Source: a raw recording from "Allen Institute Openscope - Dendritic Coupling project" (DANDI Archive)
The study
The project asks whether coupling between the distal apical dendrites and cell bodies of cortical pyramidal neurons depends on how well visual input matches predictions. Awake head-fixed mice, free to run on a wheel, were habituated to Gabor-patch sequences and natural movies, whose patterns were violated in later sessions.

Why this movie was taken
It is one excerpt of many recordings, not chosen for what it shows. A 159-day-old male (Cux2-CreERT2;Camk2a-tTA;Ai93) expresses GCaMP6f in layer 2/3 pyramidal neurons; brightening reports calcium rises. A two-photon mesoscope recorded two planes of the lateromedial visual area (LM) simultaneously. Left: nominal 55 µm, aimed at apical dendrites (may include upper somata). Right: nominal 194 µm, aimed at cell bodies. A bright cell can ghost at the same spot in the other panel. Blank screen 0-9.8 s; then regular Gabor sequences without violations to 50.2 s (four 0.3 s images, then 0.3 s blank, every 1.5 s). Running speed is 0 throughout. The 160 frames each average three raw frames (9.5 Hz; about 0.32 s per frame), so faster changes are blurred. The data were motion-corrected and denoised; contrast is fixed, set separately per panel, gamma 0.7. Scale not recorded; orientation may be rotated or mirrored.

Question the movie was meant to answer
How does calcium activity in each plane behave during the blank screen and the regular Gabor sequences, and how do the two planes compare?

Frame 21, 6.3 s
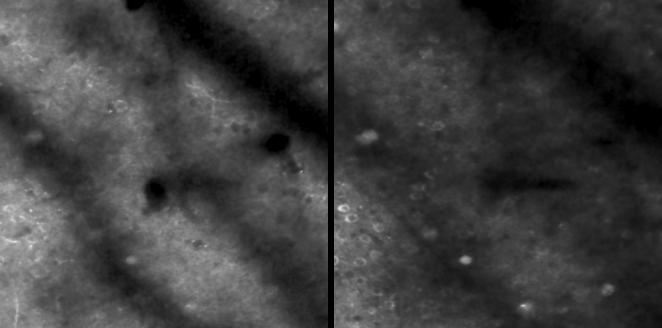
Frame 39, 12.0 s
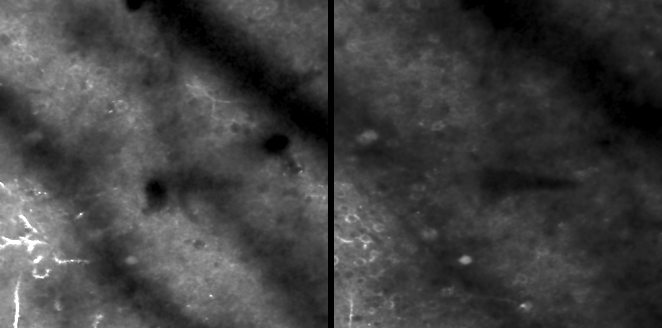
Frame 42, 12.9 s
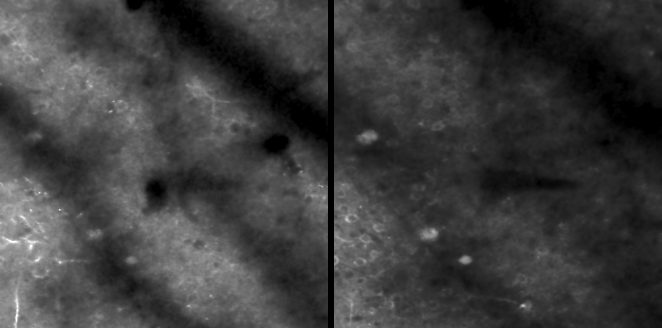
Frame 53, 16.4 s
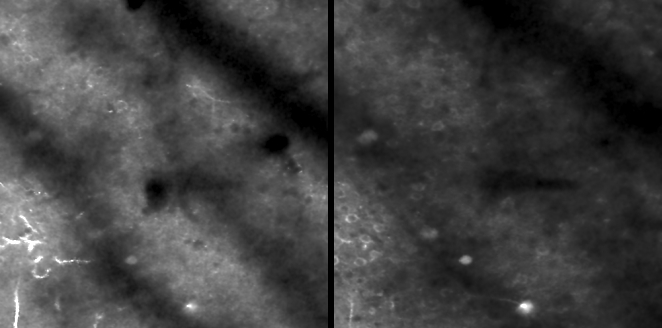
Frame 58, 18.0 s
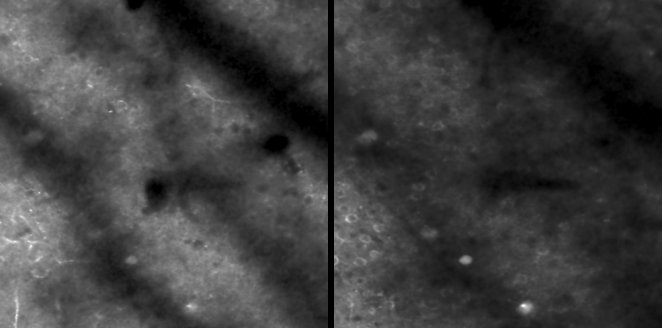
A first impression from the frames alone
Soma and dendrite light in three combinations: soma only, dendrite mainly, and both. The small soma that jumps at 4.1 s lies at the same position as the later dendrite-bearing cell, a match the notes did not make. At 4.1 s the soma is bright, with no clear process and no lit shallow segment. At 12.6-12.9 s the process is clear while the soma is still dim. At 14.2 and 29.0 s the soma, process and shallow segment are all bright. If this is one neuron, the movie contains somatic calcium without evident dendritic invasion, and dendritic calcium before a clear somatic rise (inference). The soma-process comparison is within one plane, so it avoids the ghost problem. Alternatives: a second small cell overlaps the soma and fired at 4.1 s; the process belongs partly to the blurred soma it points toward, which was active at 12.6-12.9 s; or the 4.1 s event was a few spikes too weak to show in a thin process.

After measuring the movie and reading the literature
Early dendrite glow is probably a denoising artefact
A nerve cell's branch seems to light up seconds before its cell body, but the early glow starts about 10 movie frames (3.2 s) before each of the three firing events that could be checked, and similar steps precede 224 of 294 events in five other movies, so it is most likely later activity leaking backwards through the denoising software, which could not be tested directly without the undenoised movie.

The test that would settle this, the undenoised movie, could not be run. The first reader proposed that one deep-plane neuron shows calcium in its soma alone (4.1 s), mainly in its dendrite (12.6-12.9 s), and in both (14.2 and 29.0 s).

The pictures are largely as described. The soma at 4.1 s matches the later one (footprint r=0.965, centroids 0.7 px apart), though the ghosts match less well (r=0.81). The process is visible at 12.3-13.3 s while the soma, apart from a constant bright spot, is at rest. One detail fails: at 4.1 s the process rises 58 units proximally and 29 in its middle, where mirrored controls rise 1-10. That event is a smaller somatic one with weak proximal invasion.

The striking claim, dendrite before soma, is not supported. The process does not fire at 12.6 s; it ramps from about frame 32, then jumps with the soma at frame 44. A rise begins about 10 frames ahead in all 3 events that could be checked, though it is small before the first. The ramp fits the later event summed over 10 frames each side, 30 raw frames, with gains of 0.039-0.042 in four segments; that gain predicts the next event's pre-rise in the proximal and distal process (80 vs 76, 33 vs 35). Similar steps precede 224 of 294 onset frames in five other movies, clear in three, weaker in one, not shown in one. Neurons are unlikely to share this lead; a denoiser borrowing from future frames would give it. Averaging three raw frames cannot.

Several measurements do not fit neatly. A free linear ramp fits E2 slightly better; the soma shows no leak; three segments exceed the prediction before E3. The mechanism is therefore inferred: the record confirms denoising but not the method. The nearest paper opened, PMC10555843, says such methods use past and future frames and are biased when imaging is slow. What is left as new is a worked example, and the search was limited.

What remains is ordinary: dendritic signal is graded between events. Mid-process to rim ratio is 0.11, 0.154, 0.031 and 0.20 in four events of one neuron. Amplitude-dependent coupling is known in layer 5 and branch-specific calcium in layer 2/3 slices. Saturation, a second active soma and the denoiser prevent a stronger claim.

If the ramp vanishes in the undenoised movie, leakage is proved; if it persists, a dendritic precursor is back. Until then, soma-dendrite timing within about 3 s should be read with caution in these denoised movies.

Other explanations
(a) True dendritic calcium before the soma. For: thin processes and the soma's bright spot ramp while the rest of the soma does not, a linear ramp fits E2 slightly better, and the E3 ramp in three segments exceeds the leak prediction. Against: the 10-frame onset in 3 of 3 testable events, out-of-sample gain, and similar steps in 224 of 294 other onset frames. About 0.1.
(b) The process belongs to the blurred soma active at 12.6-12.9 s. For: that soma is bright then, and one of its dendrites points at the distal branch in frames 93-94. Against: the ramp starts about 3 s earlier and the process joins the lower soma's bright spot. As cause of the ramp, about 0.03; as contributor to the distal signal at 29.0 s, about 0.4.
(c) A second small cell overlaps the soma and fired at 4.1 s. For: brighter upper-left half, ghost r=0.81. Against: footprint r=0.965, 0.7 px shift, and the same process lights weakly. About 0.1.
(d) Few spikes, process too dim to notice. For: rim rise 267 against 688-1302, process above mirrored controls. Essentially the preferred reading of 4.1 s. About 0.8.
(e) Focus or motion change. Against: control lines do not move at the events. About 0.02.
(f) Dual-plane ghosting. Cannot explain the within-plane comparison; leaves the shallow segment's identity uncertain, since a weak spot appears at the same place in the deep plane.

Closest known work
Nearest, opened: PMC10555843 (SUPPORT; passages). It says DeepInterpolation and DeepCAD-RT predict the current frame from past and future frames and give high bias when imaging is slow relative to the signal. Same: the proposed mechanism. Differs: voltage imaging. Left as new: only a worked example, a false dendrite-first ramp of about 3 s in this dataset.
PMC10766531 (SRDTrans; passages): methods relying on adjacent frames distort structures and fluorescence kinetics at low rates. Same: class of error. Differs: no soma-dendrite timing case in the passages read.
PMC9931589 (DeepCAD-RT; passages): describes DeepInterpolation as using interframe correlations, with a model pretrained on Ai93 data. Differs: no leakage described there.
PMC8833814 (DeepInterpolation; tried, not available).
PMC6974354 (Francioni 2019; passages): smaller transients are more often undetected distally; single spikes can be seen in the dendrite and not the soma. Same: amplitude-graded coupling. Differs: layer 5 apical dendrites.
PMC8979587 (layer 2/3 slices; passages): some branches show little calcium influx after back-propagating spikes. Differs: slice, not event-to-event variation.
PMC10860604 (passages): same project line; different neurons for somata and dendrites.

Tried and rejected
Soma halo as source of the weak process rise at 4.1 s: rejected with mirrored lines. Two overlapping cells: disfavoured by footprint and centroid. A dendrite-only event at frames 118-123: rejected, difference images show small isolated spots near (174,302) and (128,296), no lit process. Following the cell into the earlier session: not seen active. Frame averaging and display as cause: three raw frames per movie frame can spread a signal by at most one movie frame, not 10, and the excerpt's edges are far from E2 and E3 (reasoning, not a test); E1 lies 13 frames from the start, so its baseline is short. Many small regions share one onset frame, so t values were recomputed over distinct onset frames. Not available: undenoised frames, 28 Hz traces, z-stack. A search for the name DeepInterpolation returned nothing, and the last two searches were refused at the limit, so absence from print is weakly tested.

